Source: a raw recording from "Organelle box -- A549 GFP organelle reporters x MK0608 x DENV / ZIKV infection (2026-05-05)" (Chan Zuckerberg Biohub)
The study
Live A549 human lung adenocarcinoma cells carry one GFP organelle marker and one mCherry virus reporter. They are filmed with or without dengue or Zika virus, and with MK-0608, an inhibitor of viral genome replication, or its solvent DMSO. The collection lets organelles and reporters be compared across these conditions.

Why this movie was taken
It is one field of well G3, uninfected with 30 µM MK-0608, a drug-only control; fields of a well may overlap and are not independent replicates. Top left: GFP-G3BP1, a stress granule marker (maximum projection, perhaps not the cells' whole depth). Top right: label-free phase, one plane. Bottom left: mCherry pAL17, a Zika translocation sensor; from general knowledge, such sensors sit in the endoplasmic reticulum and move into the nucleus when cut by viral protease. Bottom right: merge, GFP green, mCherry magenta. Four frames, at 0, 6, 12 and 18 h after the first frame; cells can move, divide or detach unseen between them. Spinning-disk confocal, 0.353 µm per pixel, fixed contrast, gamma 0.7; brightest parts can saturate. Bleaching, drift and focus are uncorrected. The field was not chosen for what it shows.

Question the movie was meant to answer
Without virus but with the drug, how are G3BP1 and the reporter distributed in the cells, and do these distributions or the cells change over 18 h?

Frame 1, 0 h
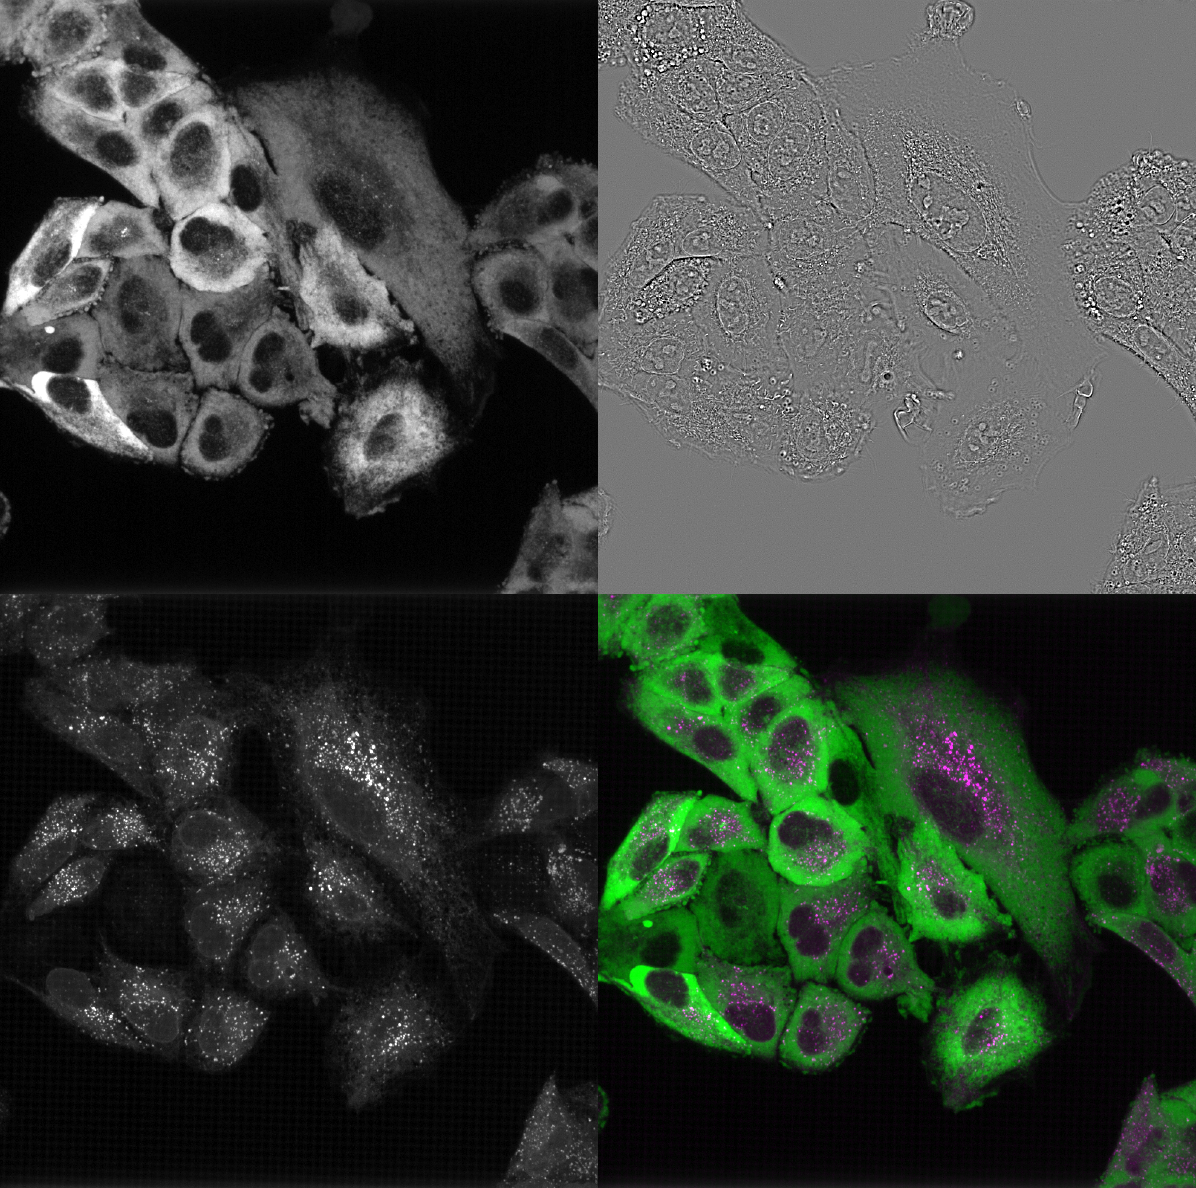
These A549 cells, grown in epithelial islands, carry two sensors of infection in a setting with no virus to trigger them. G3BP1 is an RNA-binding protein that normally stays dispersed in the cytoplasm. When stress stalls translation, it condenses with untranslated mRNA into stress granules. The pAL17 sensor should stay on ER membranes until a viral protease cuts it and its mCherry part enters the nucleus, as in a published sensor of this design (PMC9640912). MK-0608 is a nucleoside analogue aimed at the viral polymerase, so this field tests whether the drug alone disturbs either sensor or the cells.

At this first time point the cells look unstressed. G3BP1 fills the cytoplasm smoothly and is largely excluded from nuclei, at levels that differ widely between neighbours, probably from uneven expression and cell thickness. One compact bright spot in a cell at the island's left edge is too isolated to call a stress response.

The sensor is brightest in puncta beside the nuclei. Fainter nuclear rims and, in flat lamellae, a fine mesh suggest that part of it is in the ER, and no nucleus shows strong accumulation. The puncta are perhaps lysosomes, where acid-resistant mCherry can persist, though no marker here identifies them. A few cells show almost no sensor. One very large, spread cell, possibly polyploid, already bridges the left and right islands with its lamella.

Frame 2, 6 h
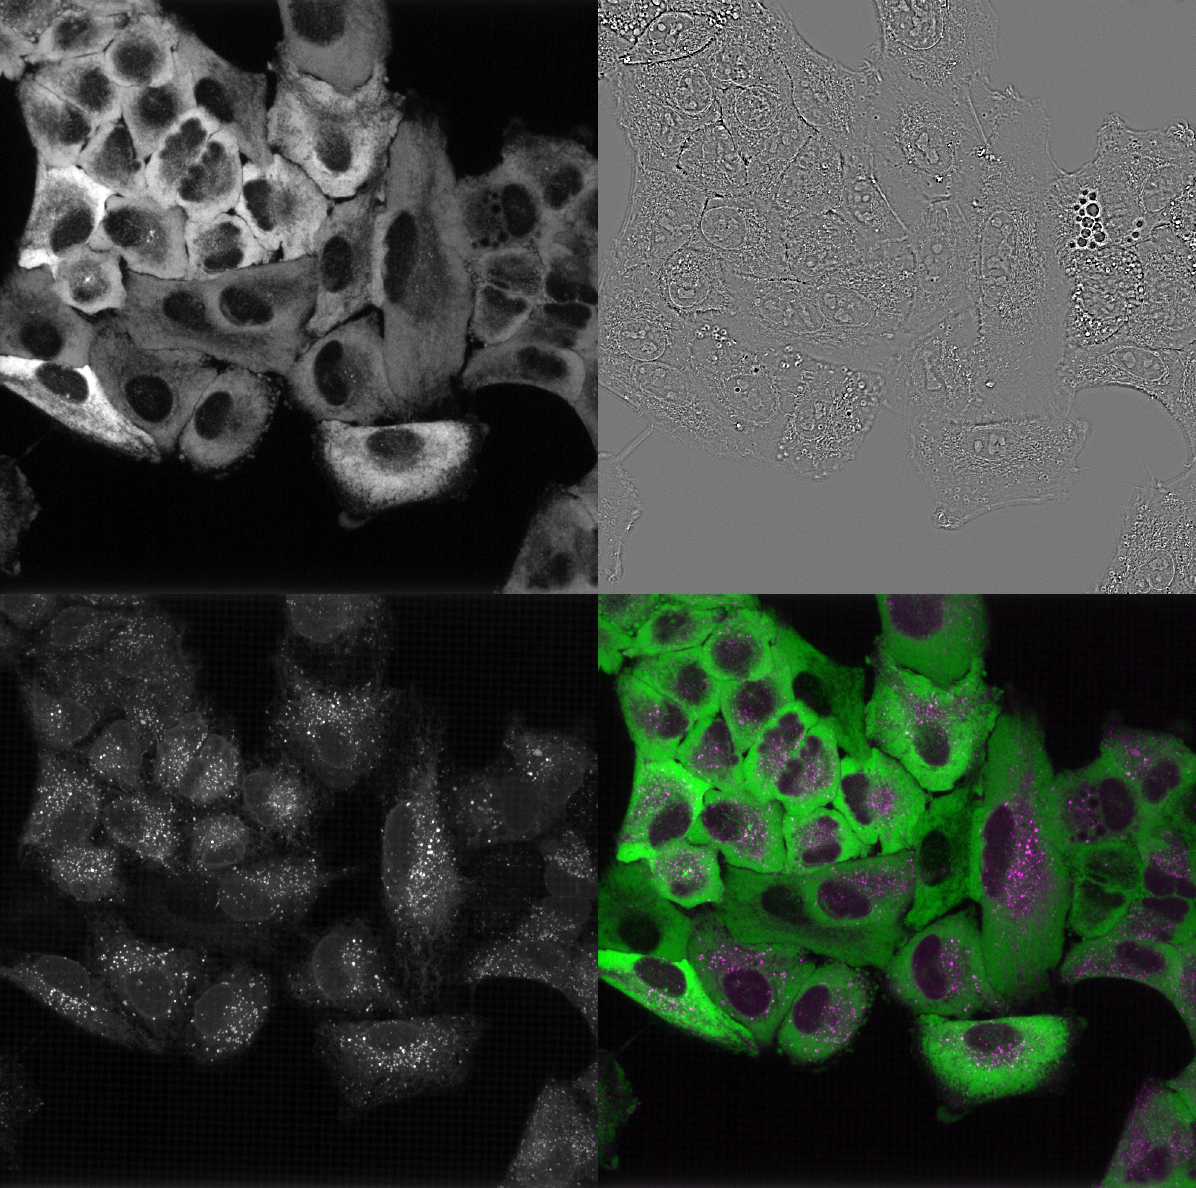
The cells have kept moving under the drug and have probably divided as well. In the right island, a rounded cell with one nucleus and almost no sensor at 0 h has given way to two sensor-poor cells with facing nuclei, separated by a fresh-looking border. They are probably its daughters, since low sensor expression marks them out from their neighbours. A similar mirror-image pair lies in the left island, which looks more crowded. Cells now cover about 69% of the field, up from 60%.

The very large cell is probably the narrow, elongated one between the islands. It seems to have drawn in its broad lamella while left-island cells spread into the space it gave up, and a new cell has appeared at the upper edge.

G3BP1 remains diffuse and cytoplasmic, so translation has probably not stalled broadly. The earlier compact spot is gone, and only small specks show in a few cells. The sensor stays in perinuclear puncta with nuclear rims, as expected for an ER-anchored protein, and no strong nuclear accumulation.

One right-island cell now holds clustered round vesicles up to about 3 µm wide that exclude G3BP1. A few smaller ones lay there at 0 h, so they have probably enlarged. They look dark in phase where protein-dense nucleoli look bright, which favours fluid-filled vacuoles over lipid droplets, whose refractive index is high (PMC6027917); focus can alter this contrast. A single cell cannot implicate the drug.

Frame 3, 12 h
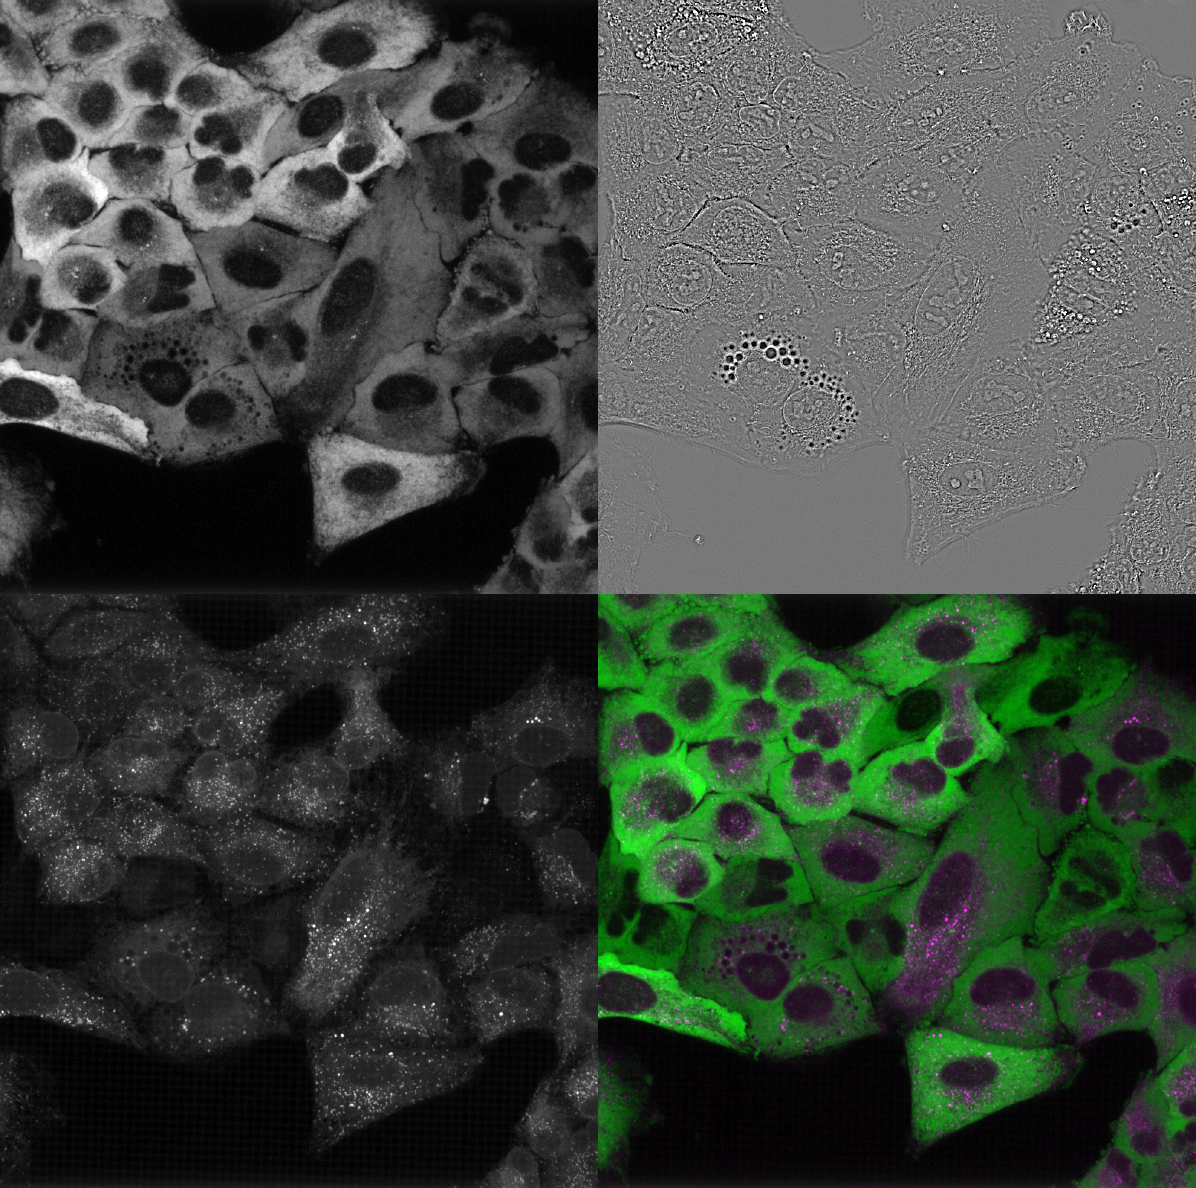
The cells have filled much of the free space around and between the islands, covering about 82% of the field, so motility and adhesion persist after 12 h. The large cell now lies obliquely among its neighbours, with a broad lamella on one side and its sensor puncta gathered on the other, so its earlier narrowing was probably a reversible shape change. The sensor-poor pair in the right island is still closely apposed, as sister cells often are.

Two adjacent cells at the lower edge, probably the ones there at 6 h, now hold arcs of round, G3BP1-excluding vesicles around their nuclei. Fewer remain in the right-hand island. As the vesicles appeared, these two cells lost more than half of their distinct sensor puncta, from about 120 to 50, while the field's total fell by about a tenth. If the puncta are lysosomal, swelling endolysosomes could explain both changes, though this is a guess; macropinosomes remain possible. Two uninfected DMSO fields and two other fields of this drug well show no comparable clusters, so this looks like a response of a few cells rather than a general drug effect.

G3BP1 otherwise stays diffuse, with no widespread stress granules. The sensor remains cytoplasmic and punctate without strong nuclear accumulation. Its puncta are dimming, but they also dim in DMSO, so bleaching, turnover or focus is enough to explain it. Many nuclei look lobed, as some did from the start; lobed nuclei are also common in DMSO from the first frame, so the drug is not needed to produce them.

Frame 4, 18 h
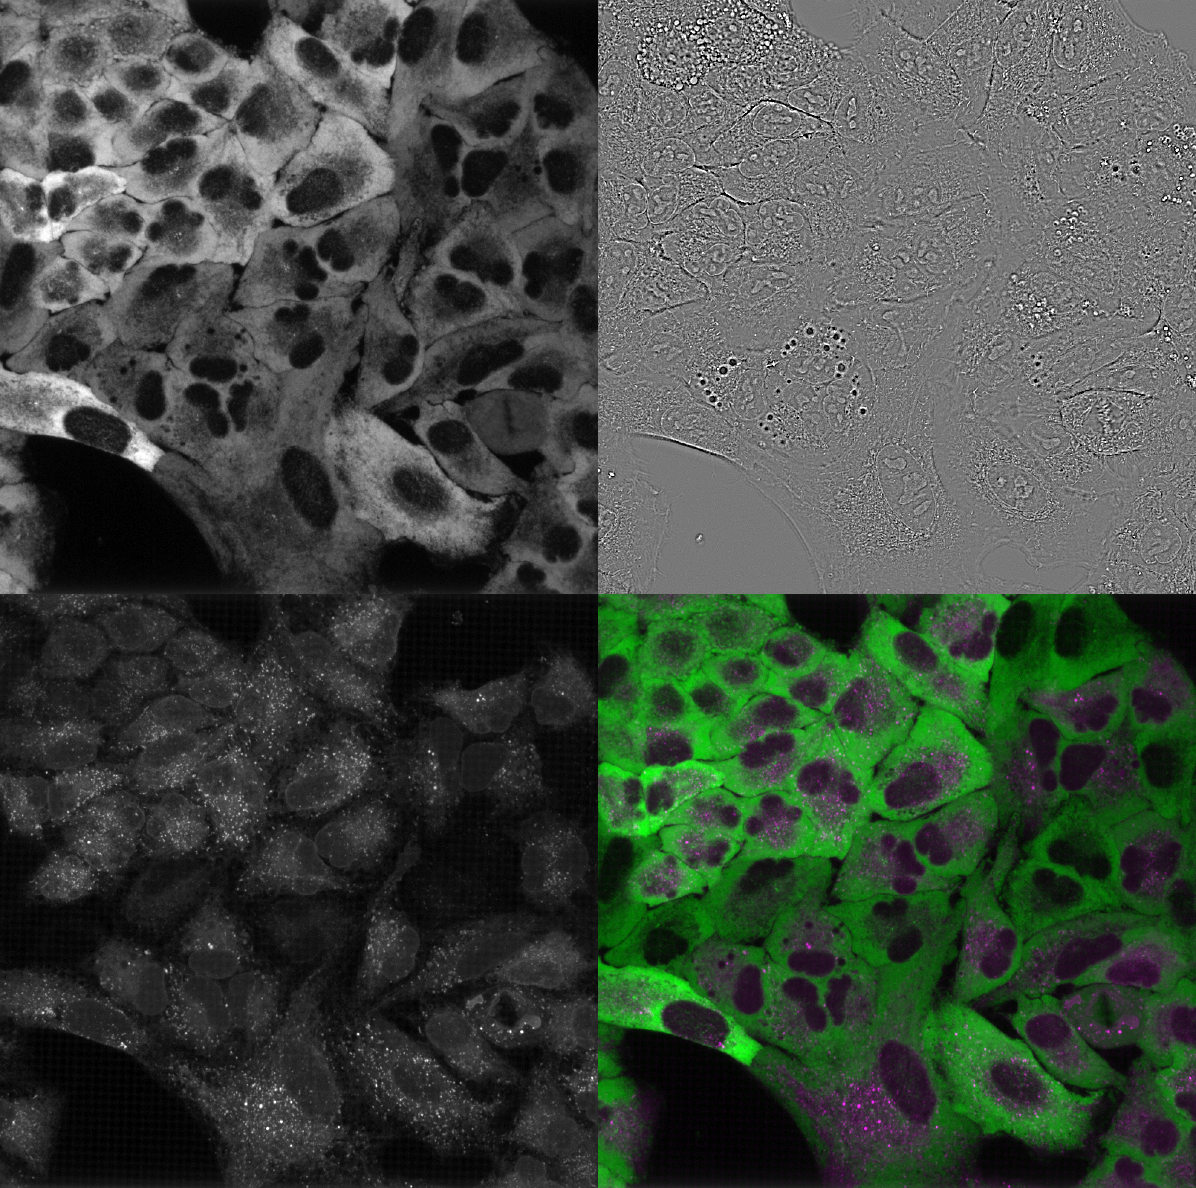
The cells can still enter mitosis 18 h into the movie. One rounded cell in the right-hand group has lost its nuclear outline, so G3BP1 fills it except for a thin bar, almost certainly the chromosomes aligned at metaphase, which phase also shows. Its sensor is cleared from a zone around this bar and lies outside it in puncta and bright, sheet-like patches, probably ER. A freed, soluble mCherry would be expected to enter that zone once the nuclear envelope opened, so most of the sensor is probably still membrane-bound. The vesicles at the lower edge are now fewer and spread around more nuclei, as would happen if those cells divided, though fusion or neighbours moving in is possible.

Migration continues, and cells now cover about 95% of the field. The large cell, recognisable by its oval nucleus and dense sensor puncta, has probably moved into the lower gap and spread along the free edge; if so, its nucleus travelled about 70 µm in 6 h, against 20 to 25 µm in each earlier interval.

Many cells have lobed or separate nuclear bodies, perhaps from faulty chromosome segregation. Uninfected DMSO cells show the same shapes, so these probably belong to the cell line or culture rather than to the drug.

Interphase G3BP1 remains diffuse, with only small specks, and the sensor still shows no strong nuclear accumulation. In a Zika-infected DMSO field at 18 h, bright G3BP1 granules and sensor-filled nuclei are plain, so both sensors can report infection and neither does so here.

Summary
A549 cells carry two infection-related reporters here. G3BP1 condenses into stress granules when translation stalls. The pAL17 sensor should stay in the ER until viral protease releases its mCherry part into the nucleus. With no virus present, the movie follows cells under MK-0608 alone.

At 0 h, the cells form islands already bridged by one very large cell, with diffuse cytoplasmic G3BP1 and sensor mostly in perinuclear puncta. They then migrate, spread and probably divide, covering about 60, 69, 82 and 95% of the field in turn. A sensor-poor cell at 0 h has probably become two by 6 h, and a metaphase cell at 18 h shows that mitotic entry continues. The very large cell probably narrowed, respread and moved to the free edge by 18 h. Clustered vesicles that exclude G3BP1 fill one right-island cell at 6 h, where a few small ones lay at 0 h, then two lower-edge cells at 12 h, and sit around more nuclei at 18 h. Neither reporter changes compartment broadly.

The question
The movie answers it for this field. In all four frames, G3BP1 is mainly diffuse and cytoplasmic, largely excluded from interphase nuclei, with only isolated spots or specks that do not build up. The metaphase cell at 18 h is the expected exception, because its nuclear envelope has broken down. The sensor stays cytoplasmic and punctate, with faint nuclear signal and rims but no strong accumulation. A Zika-infected DMSO field shows bright granules and sensor-filled nuclei by 18 h, so the silence here is meaningful. The puncta dim over 18 h, but so do those in two uninfected DMSO fields; bleaching, focus or turnover could explain it. The cells do change: they crowd and fill free space, as DMSO cells also do (from under 60% to 86–89% cover). No drug effect is evident, but a few fields cannot exclude a small one, and six-hour gaps could hide transient stress granules.

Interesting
1. Lobed or separate nuclear bodies are common by 18 h, but also in uninfected DMSO cells from the first frame. They probably belong to the cell line or culture, through faulty segregation, failed cytokinesis or crowding. Confidence that the drug is not required is fairly high; the mechanism is unknown. A DNA marker filmed every few minutes, with unilluminated wells to test for phototoxicity, would separate these.

2. Vesicles up to about 3 µm exclude G3BP1 in a few cells, and at 18 h surround more nuclei, perhaps after division. They are dark in phase where nucleoli are bright, which favours fluid-filled vacuoles over high-index lipid droplets (PMC6027917). The two lower-edge cells lost over half their sensor puncta as vesicles appeared, hinting at swollen endolysosomes; macropinosomes, which can form fluid-filled vacuoles in A549 cells (PMC9267113), are an alternative. Two DMSO fields and two other fields of the drug well lack such clusters, so a general drug effect is unlikely. A fluid-phase tracer, LAMP1, a neutral-lipid dye and lineage tracking would tell.

3. The sensor is brightest in puncta, with only a faint ER-like mesh and nuclear rims, and some cells show little of it. DMSO cells share the puncta, so they are not a drug effect. Lysosomal mCherry after ER turnover is plausible, with moderate confidence. Such turnover could limit the sensor available for cleavage, though infected cells still light up their nuclei. SEC61B and LAMP1 colocalisation and lysosomal inhibition would test this.

